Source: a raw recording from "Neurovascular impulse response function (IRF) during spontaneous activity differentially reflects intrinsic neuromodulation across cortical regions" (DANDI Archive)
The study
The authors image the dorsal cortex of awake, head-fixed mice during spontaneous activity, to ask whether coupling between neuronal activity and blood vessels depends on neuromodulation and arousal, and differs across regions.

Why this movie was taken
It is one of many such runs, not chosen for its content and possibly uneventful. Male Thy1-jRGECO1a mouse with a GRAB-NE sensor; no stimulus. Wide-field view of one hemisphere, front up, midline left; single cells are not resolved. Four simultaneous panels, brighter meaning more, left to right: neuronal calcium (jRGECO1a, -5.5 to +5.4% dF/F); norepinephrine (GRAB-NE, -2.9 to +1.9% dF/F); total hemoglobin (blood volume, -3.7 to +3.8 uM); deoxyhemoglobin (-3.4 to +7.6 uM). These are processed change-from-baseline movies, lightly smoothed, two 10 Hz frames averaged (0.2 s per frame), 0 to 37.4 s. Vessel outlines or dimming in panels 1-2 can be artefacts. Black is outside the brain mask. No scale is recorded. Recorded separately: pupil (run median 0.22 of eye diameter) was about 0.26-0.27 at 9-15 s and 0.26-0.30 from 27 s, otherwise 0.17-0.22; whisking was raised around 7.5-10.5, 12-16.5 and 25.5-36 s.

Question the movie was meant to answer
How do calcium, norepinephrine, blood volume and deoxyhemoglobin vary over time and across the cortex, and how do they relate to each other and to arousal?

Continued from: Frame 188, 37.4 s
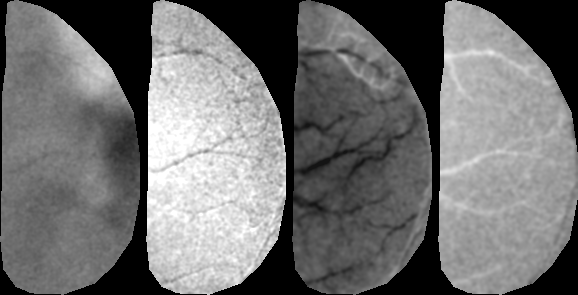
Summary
In this awake cortex, blood volume combines a local part that follows nearby neurons and a cortex-wide part that moves opposite to norepinephrine. A similar split into local and global parts, the global one linked to pupil size, is known in mouse visual cortex (PMC4922613). Oxygenation follows flow: inflow washes deoxyhemoglobin from tissue and veins about 1 s later, and reduced inflow lets it accumulate.

While the pupil was not enlarged, neuronal bursts were often followed 0.8-1 s later by filling of nearby arterioles (3.8, 7.0-7.4, 15.4-16.0 and 19.2 s). Blood volume rose almost cortex-wide around whisking onset (8.4 s), after the 22.6 s burst (23.4 s) and after the strongest burst at 25.2-25.4 s (26.0-26.8 s), when GRAB-NE was at its lowest.

When the pupil was enlarged, norepinephrine rose at 10.0-10.6 s, reached its highest plateau at 29.0-30.4 s and was raised again from 35.6 s. Arterioles constricted around these rises, with volume lowest at 11.0-11.4 and 31.6-32.2 s and low again from 36.4 s. Deoxyhemoglobin peaked later (12.4-12.6 and 32.4 s). Volume recovered first, then the excess cleared.

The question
The movie answers partly. Calcium was patchy and changed within tenths of a second; norepinephrine was broad. Where a region's calcium departed from the cortex average, its blood volume departed the same way 0.8-1.0 s later (correlation about 0.6). This coupling was weaker with the pupil enlarged (0.15 against 0.28 uM per 1% calcium). Cortex-wide blood volume instead ran opposite to GRAB-NE (correlation about -0.8, GRAB-NE leading by about 0.6 s), and during arousal it fell even where neurons were active (28.4-30.8, 36.0-36.4 s). Both relations also appear in another run of this mouse and two of another mouse, although there GRAB-NE and volume change almost together. Hemoglobin absorption contaminates wide-field fluorescence (PMC12119086), and the vein shadows here are large enough to shift the apparent timing, so which comes first is unsettled; at 8.8-9.8 s constriction began before norepinephrine was clearly raised. Whisking overlapped. One clip with few arousal episodes shows association, not cause.

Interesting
1. The frontal arteriole looks filled throughout, but it constricts too: by about 4.2 uM at 8.4-11.2 s, the same as the cortex average. Its swings are only about half to two thirds of those in central and lateral arterioles, in both runs of this mouse, and it fills relative to the cortex about 1 s after frontal neurons fire. Weaker adrenergic sensitivity or stronger local drive could explain this. I am fairly sure of the pattern, not the cause. Test: measure its diameter by two-photon imaging while silencing local neurons or blocking alpha-adrenergic receptors.

2. Blood volume recovers nearly uniformly while many neurons are quiet (11.6-12.8, 32.2-33.0 s). Release from norepinephrine or a systemic rise in flow could drive it, but deoxyhemoglobin absorption may account for much of the GRAB-NE decline beforehand. In other work locus coeruleus activation has lowered or raised cortical flow (PMC12516802). Confidence is low to moderate. Test: record blood pressure and a hemoglobin-matched inert fluorophore while silencing or activating locus coeruleus.

3. Coupling gain differs by region: frontomedial volume moves about 0.37 uM per 1% of local calcium, lateral 0.15 and posterior 0.12. Brief posterior bursts bring little filling (3.8-6.2, 16.6-19.2 s), yet posterior vessels fill after widespread activity (23.4, 26.0 s). Confidence is low. Test: deliver matched optogenetic activation to frontal, lateral and posterior cortex at fixed pupil size.

